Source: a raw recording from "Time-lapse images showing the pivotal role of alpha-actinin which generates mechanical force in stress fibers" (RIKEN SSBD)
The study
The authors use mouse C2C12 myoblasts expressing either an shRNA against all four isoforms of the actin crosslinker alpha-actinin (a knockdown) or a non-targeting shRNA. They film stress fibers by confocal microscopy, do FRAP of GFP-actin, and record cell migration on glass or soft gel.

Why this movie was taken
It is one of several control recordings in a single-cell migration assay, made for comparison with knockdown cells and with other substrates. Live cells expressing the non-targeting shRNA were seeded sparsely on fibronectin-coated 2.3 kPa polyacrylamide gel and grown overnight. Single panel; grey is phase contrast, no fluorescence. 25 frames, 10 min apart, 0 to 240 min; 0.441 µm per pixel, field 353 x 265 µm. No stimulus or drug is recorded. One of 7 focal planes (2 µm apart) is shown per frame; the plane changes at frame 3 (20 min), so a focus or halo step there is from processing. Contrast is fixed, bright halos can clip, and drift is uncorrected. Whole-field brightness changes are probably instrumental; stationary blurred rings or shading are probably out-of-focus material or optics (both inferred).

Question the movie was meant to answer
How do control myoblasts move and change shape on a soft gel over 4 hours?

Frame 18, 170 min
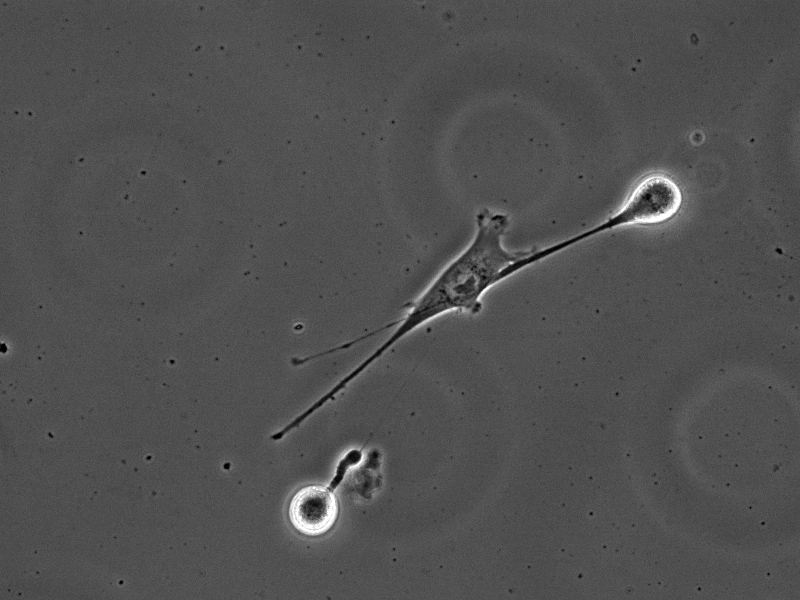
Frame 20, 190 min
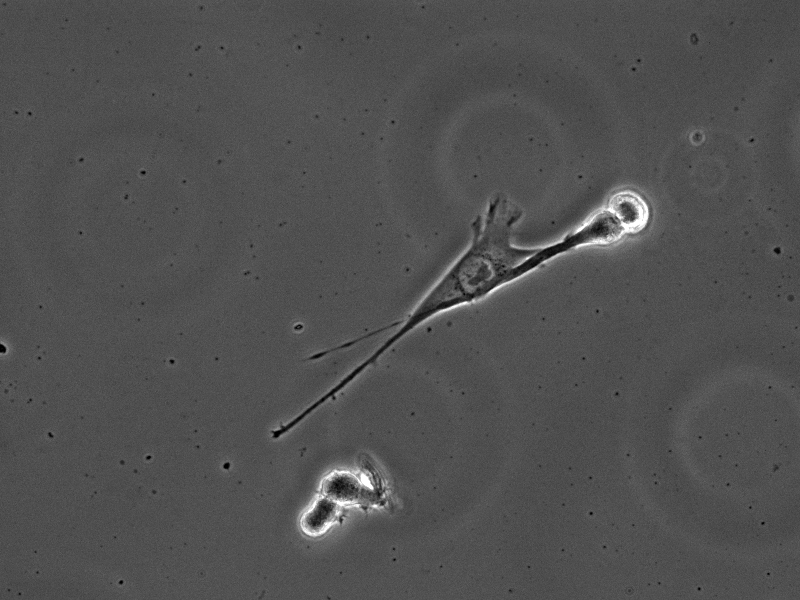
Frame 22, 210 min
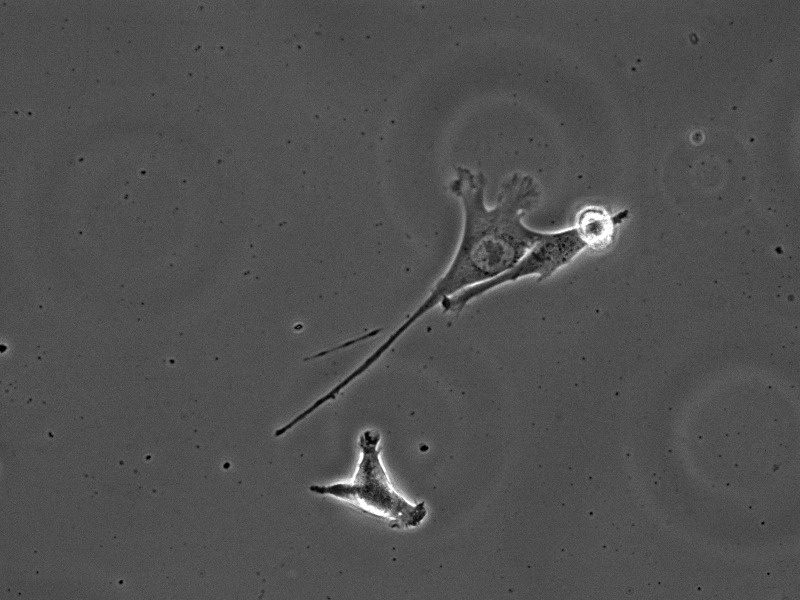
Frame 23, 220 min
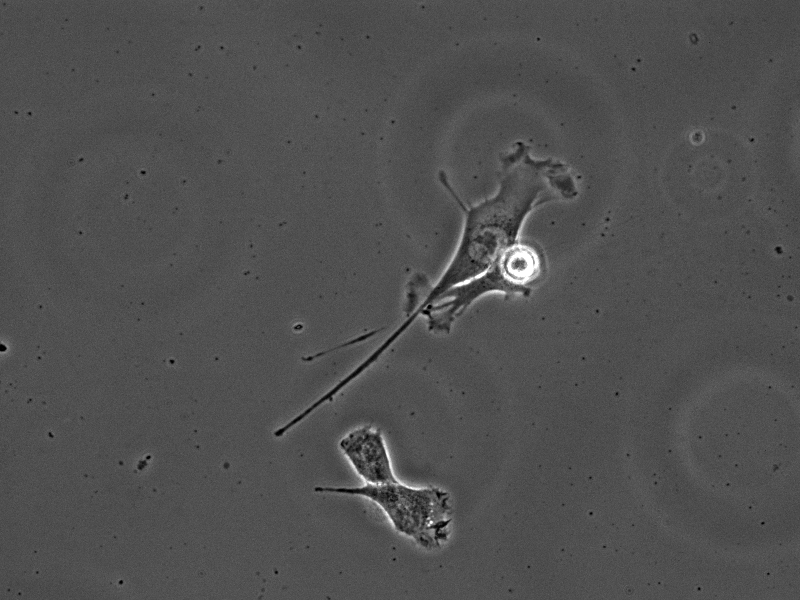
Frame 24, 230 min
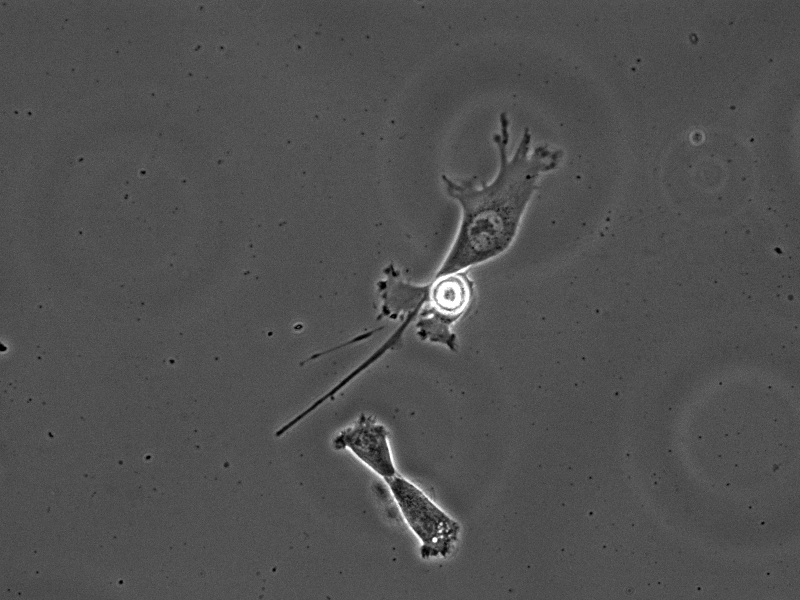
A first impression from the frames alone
Division sends the progeny back down the mother's tail and cancels her migration. Seen: the solitary cell's nucleus gained ground away from its tail for two hours. After rounding, the sphere shifts tailward before cleavage. The round daughter, and apparently its sister beneath it, then travel back almost exactly along the line of the old tail. By my rough contact-sheet estimate the sphere covers about 90 µm from 190 to 240 min and ends about 80 µm behind the mother's starting nucleus. The tail apparently broke by 200 min, yet the direction persists. Inference: the retained tail stores a direction through mitosis, so the last adhesion to survive sets the daughters' course and division can reverse travel. Guidance by the upper cell, which lies along the same line, is an alternative.

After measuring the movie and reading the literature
Round sister cell travels back beside its twin
In one of five divisions examined, a still-round daughter cell travelled 91 µm back along its mother's old tail beside a sister that had flattened first; the other four divisions do not show that a kept tail sends both daughters backwards.

The claim that a kept tail reverses both daughters holds in one of five divisions and is contradicted or unsupported in four. The tests that would settle the cause, cutting the bridge, the tail or the far attachment, cannot be run on these files.

The event itself is real. A control myoblast on soft gel advanced 39 µm away from its tail in two hours, stalled for 40 minutes, rounded, and slid about 30 µm tailward before cleavage. Its round daughter then travelled 91 µm in 50 minutes, ending 84 µm behind the mother's start and within 5 µm of the old tail line. Drift was at most 0.3 px. The images are single focal planes, without averaging or projection; the plane changed only at frame 3, long before. Clipped halos cannot create the path, but one plane hides the sphere's underside, and 10-minute frames hide how it moved.

The daughters behaved differently. The one on the tail flattened first, its front about 79 µm ahead at 200 min. The sphere crept, then jumped at 3.5 µm/min, while the gap to that front fell from 75 to 22 µm and a far-side lamella disappeared. A sphere released and carried by its sister fits this. It is inference. Gel specks near the far attachment were too few (two) to show a pull.

In all five divisions one daughter spread along a retained process while its sister was still round. Direction then varied. In 0204_4 one daughter ran 153 µm tailward and the other 44 µm away. In 0204_5 the daughter on the long tail moved 22 µm tailward, then turned and used it as a rear. In the one knockdown division both moved about 60 µm away from the long tail. In the second division here the sister axis ended 108° from the process. Two of these divisions kept one main process and still showed no long transport, so inheriting the attachment is not enough. The neighbour lying over the tail is a serious confounder, present as a whole cell body only here. Nor did division clearly cancel migration, since the mother had already stalled.

Respreading along retained attachments is known (PMC7614879), as is pulling between sisters (PMC9730121). What is left as possibly new is one long transport of a still-round sister toward the attached side. The likely source paper, PMC9958379, could not be opened, so its silence is inferred. Tens of divisions without neighbours, filmed every 10-30 seconds, with laser cuts, would decide it.

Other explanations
1) The first reader's rule, that the kept tail stores a direction and sets both daughters' course: about 7%. For: 1 of 5 divisions, plus one daughter in 0204_4 going 153 µm tailward. Against: 4 of 5. In 0204_4 the sister went 44 µm away; in 0204_5 the daughter on the long tail went 22 µm tailward, then ended 16 µm on the far side with the tail as its rear; in the knockdown both left the long tail (-61, -59 µm); in the second main division the sister axis ended 108° from the process. Directions were read by eye.
2) Guidance or pulling by the neighbour over the tail: about 25%, may add to the best explanation. For: the spread daughter followed the neighbour's lower edge, and this is the only division of the five with a whole cell body lying over the tail. Against: in 0204_4 a tail daughter ran down its tail with only a thin process crossing it; here the neighbour's nucleus moved the other way.
3) The sphere moved by its own adhesions hidden beneath it: about 13%. For: underside not visible in one focal plane. Against: it stayed round, with no clear front of its own, and moved in a jump.
4) Drift, focus or processing, or a loose unrelated cell: under 5%. Cleavage is visible; drift is at most 0.3 px. Medium flow on a weakly attached sphere is not fully excluded.

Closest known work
Nearest opened: PMC7614879 (Ganguli 2023, passages read): daughters respread along retraction fibres and re-occupy the mother's footprint, a memory of interphase shape. Same: retained attachments guide respreading, which covers the 5-of-5 result. Differs: MCF10A epithelial cells; no long transport of a round sister in the passages read. Left as possibly new: that transport, 1 event.
PMC9730121 (review, passages read): daughters pull on the bridge with nN forces while respreading apart. Same: a possible towing force. Differs: sisters separate.
PMC7619237 (passages read): elongated migrating cells keep their shape in mitosis and give unequal daughters. Differs: mainly in vivo endothelium, no tailward reversal.
PMC10553821 (passages read): modelled mitotic jump in opposite directions, then persistent migration.
PMC10104879, PMC9106588 (openings only): adhesion changes in mitosis.

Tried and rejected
Drift and focus step rejected. Bright-object threshold splits or half-detects daughters in frames 18-22, so it only checks hand-placed centres. The shared division in 0204_4 and 0204_5 was counted once. 0207_7 and knockdown 0207_6 gave no fully visible division. Gel-speck displacement as a test of pulling was inconclusive, 2 usable near specks. My earlier wording that the sister is towed whenever one daughter inherits the attachment was dropped: the two other one-process divisions speak against it. Sister identity in the second main-movie division is uncertain, so only axis and midpoint were used. Searches on towing and long-process division found no closer case. No glass movies were listed.

